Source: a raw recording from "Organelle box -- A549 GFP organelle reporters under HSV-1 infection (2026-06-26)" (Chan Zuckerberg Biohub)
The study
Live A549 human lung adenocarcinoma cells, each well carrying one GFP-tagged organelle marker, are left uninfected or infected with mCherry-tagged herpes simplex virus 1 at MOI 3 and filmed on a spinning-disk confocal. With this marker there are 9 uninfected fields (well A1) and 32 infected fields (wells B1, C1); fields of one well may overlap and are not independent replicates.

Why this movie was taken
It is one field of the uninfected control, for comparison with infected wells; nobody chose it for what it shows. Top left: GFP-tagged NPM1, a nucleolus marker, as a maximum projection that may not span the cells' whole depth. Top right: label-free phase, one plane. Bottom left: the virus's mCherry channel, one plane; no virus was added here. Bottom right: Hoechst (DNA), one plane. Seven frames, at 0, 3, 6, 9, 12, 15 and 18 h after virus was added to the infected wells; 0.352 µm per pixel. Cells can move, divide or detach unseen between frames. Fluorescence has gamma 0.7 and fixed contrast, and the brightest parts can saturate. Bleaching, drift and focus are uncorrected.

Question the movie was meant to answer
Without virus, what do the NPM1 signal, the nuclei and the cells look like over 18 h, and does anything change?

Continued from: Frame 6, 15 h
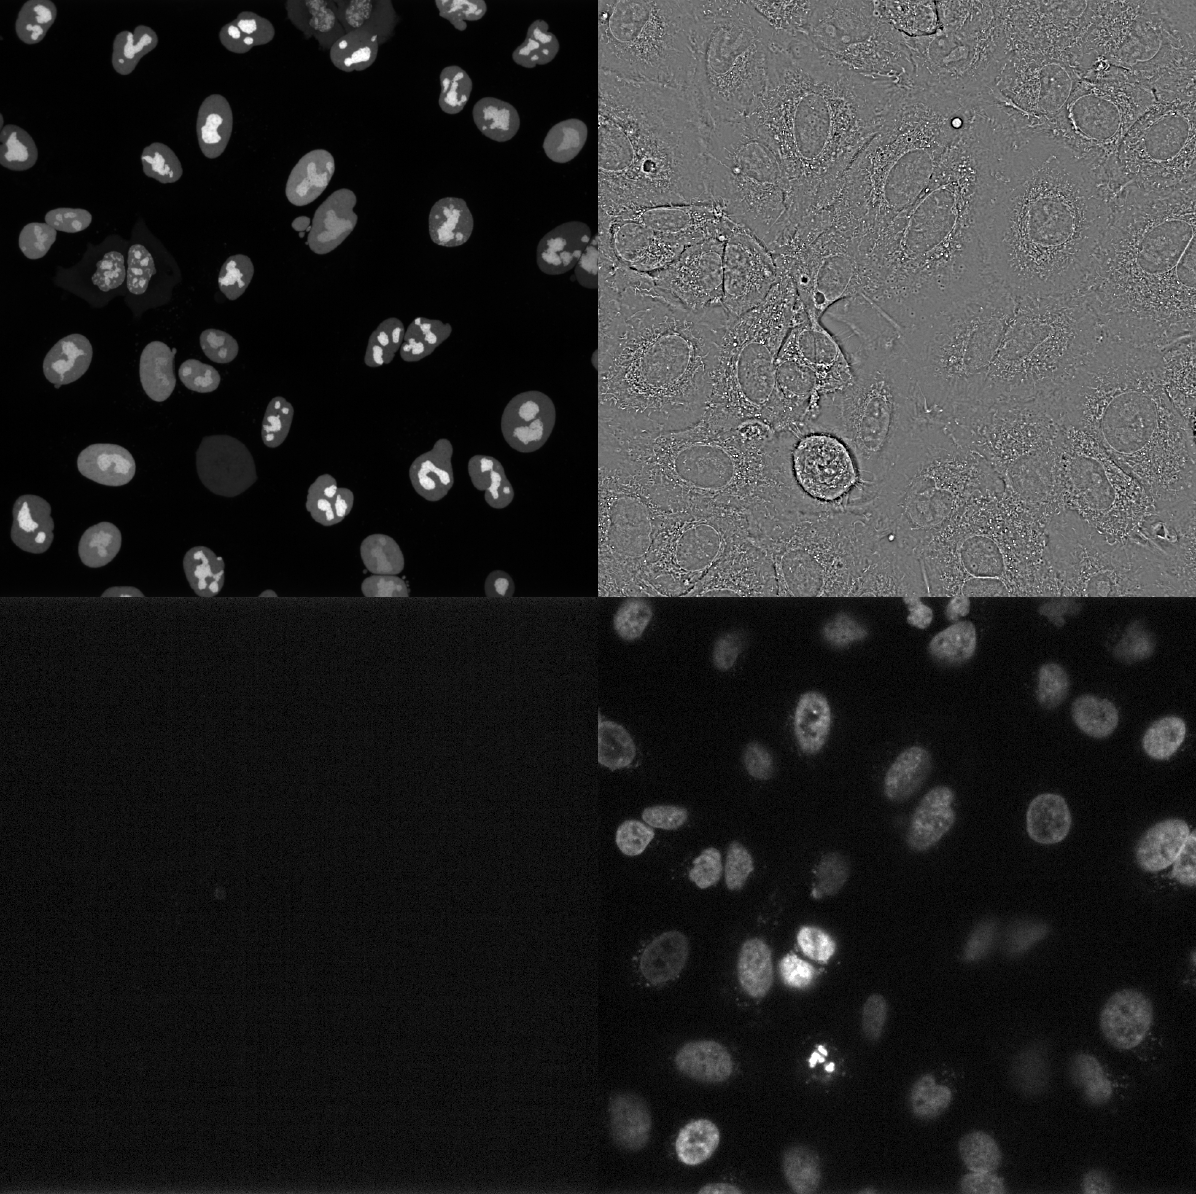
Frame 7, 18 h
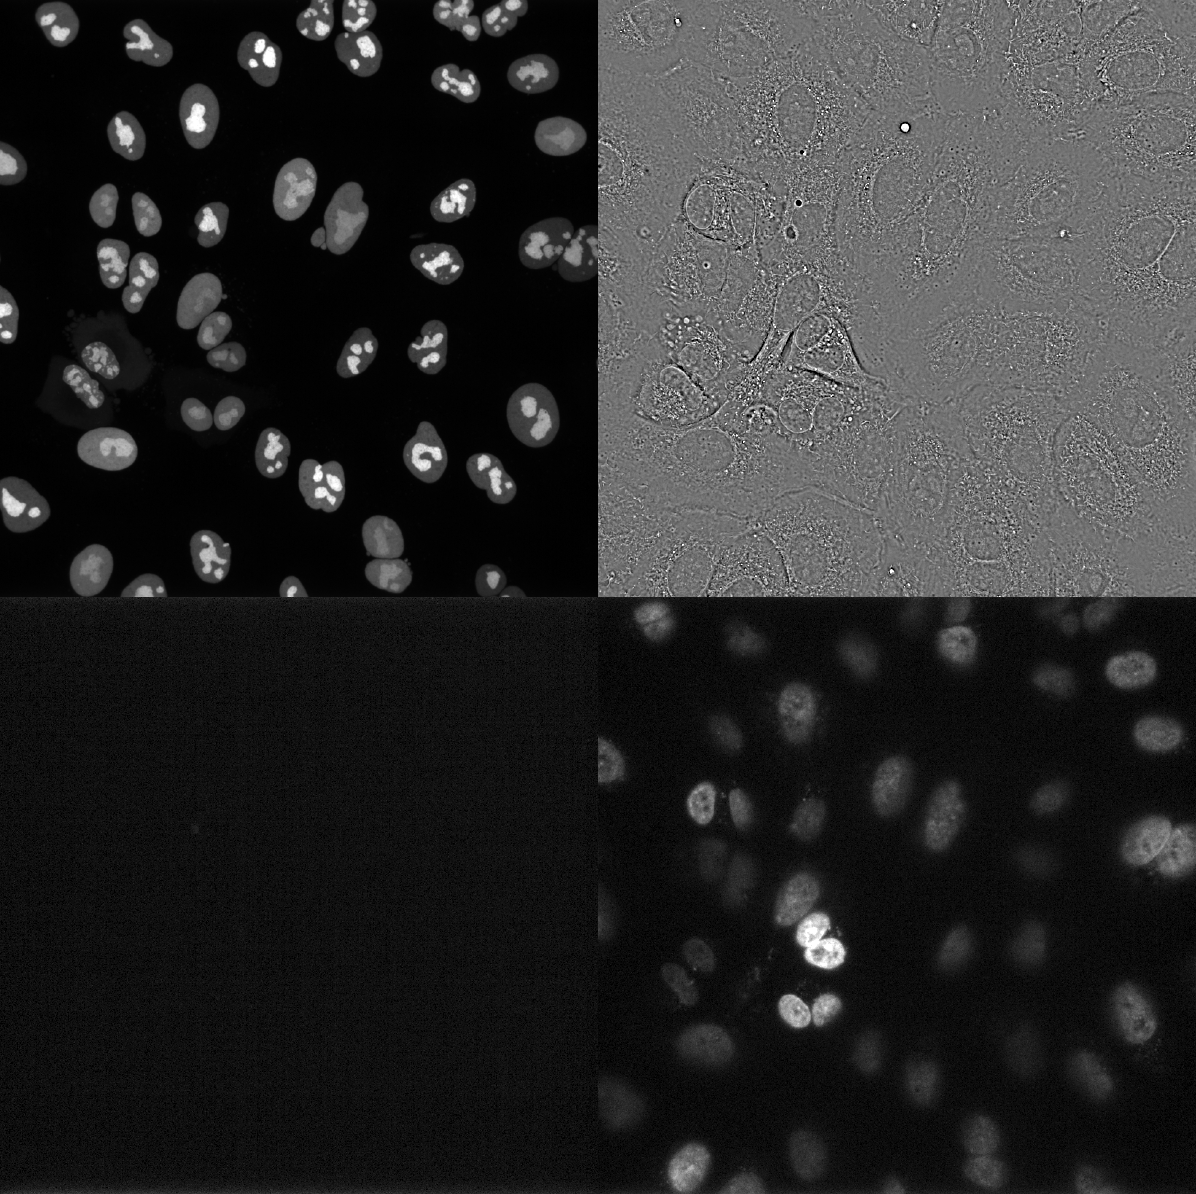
The population is still cycling, and cells caught dividing at 15 h have gone on to rebuild their nuclei. The rounded cell with clumped Hoechst has been replaced by two small, intensely Hoechst-stained nuclei with NPM1 already in nucleoli and faint in the cytoplasm. That favours a normal prometaphase and argues against the early death or abnormal mitosis I considered. Their nucleoli hold only about twice the nucleoplasmic NPM1, like their probable mother's, so this partitioning seems to pass through division.

The left-hand pair that had many small NPM1 bodies probably now has fewer, larger nucleoli and no visible cytoplasmic NPM1, as does the upper-edge pair, repeating the consolidation within 3 h. A neighbouring interphase nucleus has given way to two speckled ones with NPM1 in both cytoplasms; blebs on one cell fit recent mitotic exit. A large round nucleus farther right has probably divided too.

The faint-nucleolus cell stays faint, and the misshapen nucleus keeps NPM1 and its satellites. Over 18 h without virus, NPM1 disperses mainly and reversibly around mitosis, despite these outliers; mCherry shows only debris.

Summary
NPM1 concentrates in nucleoli during interphase, above a weaker nucleoplasmic pool. In other work, mitotic kinases halt rRNA synthesis and nucleoli disassemble; after mitosis, nuclei re-import NPM1 and prenucleolar bodies feed new nucleoli. This field fits that cycle. At 0 h most cells are in interphase, in a subconfluent sheet. They migrate and close the upper-left gap by 9 h. Cells with condensed chromosomes and NPM1 throughout appear at 6, 12 and 15 h. Probable daughter pairs appear from 9 h; those at 12, 15 and 18 h with many small NPM1 bodies and cytoplasmic NPM1 are probably just out of mitosis. The 12 and 15 h pairs probably consolidated their nucleoli within one 3 h interval, and the rounded 15 h cell gave two nuclei by 18 h. Nuclei more than doubled, from about 22 to 50 including cut-off ones, through division plus cells entering. A cell rounded at the right edge at 3 h had mostly left the field by 6 h, so its fate is unknown; no death was seen.

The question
Without virus, most interphase cells keep compact or lobed nucleoli and intact nuclei for 18 h, while the sheet becomes denser. NPM1 disperses mainly around mitosis and returns. Interphase cells form two groups, with nucleolar NPM1 about four to six or about two times the nucleoplasmic level; both last to 18 h and occur in three other uninfected fields. Nuclei with a ratio below 1.5 stay rare here: none of 19 whole nuclei at 0 h, one of 38 at 18 h. In one infected field they rose from 1 of 22 to 11 of 12. mCherry shows only a debris-associated spot. Hoechst varies between frames, with clear blur at 3 h, so it is weak evidence for chromatin change.

The movie answers this clearly for the general pattern, and partly for rates and individual fates, because 3 h gaps hide whole mitoses. One field cannot define the normal range, and one infected field is only an illustration.

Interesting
1. The misshapen cell had cytoplasmic NPM1 at 0 h but nuclear NPM1 from 3 h, with nearly unchanged total and lasting satellite bodies. Post-mitotic cells here share its cytoplasmic NPM1 and dim, broken-up nucleoli, and its single nucleus is unusually large, so failed division with micronuclei now fits better than rupture and repair, though neither is excluded. Minute-scale imaging with lamin and NLS reporters, plus DNA content, would separate these.

2. One left-hand cell had only faint nucleolar patches from 6 h to 18 h. It probably entered already faint at the left edge at 3 h rather than losing its nucleoli, so it looks like the extreme of the low-contrast group, whose probable daughters keep low contrast. Persistence is fairly certain; whether this reflects a subclone, tag level or low rRNA synthesis is unknown. Nascent rRNA labelling, fibrillarin and total NPM1 staining would test it, with low-dose actinomycin D as reference.

3. The small abutting nuclei stayed intensely Hoechst-stained, paired and apparently undivided throughout. They could be arrested sisters, a binucleate cell, or cells that export Hoechst poorly. A Hoechst-bright neighbour probably divided between 12 and 18 h into two bright daughters, so bright staining alone does not mean arrest or dying, and poor export gains weight. A membrane marker, cell-cycle reporter, fixed DNA quantification and ABCG2 inhibition would help.

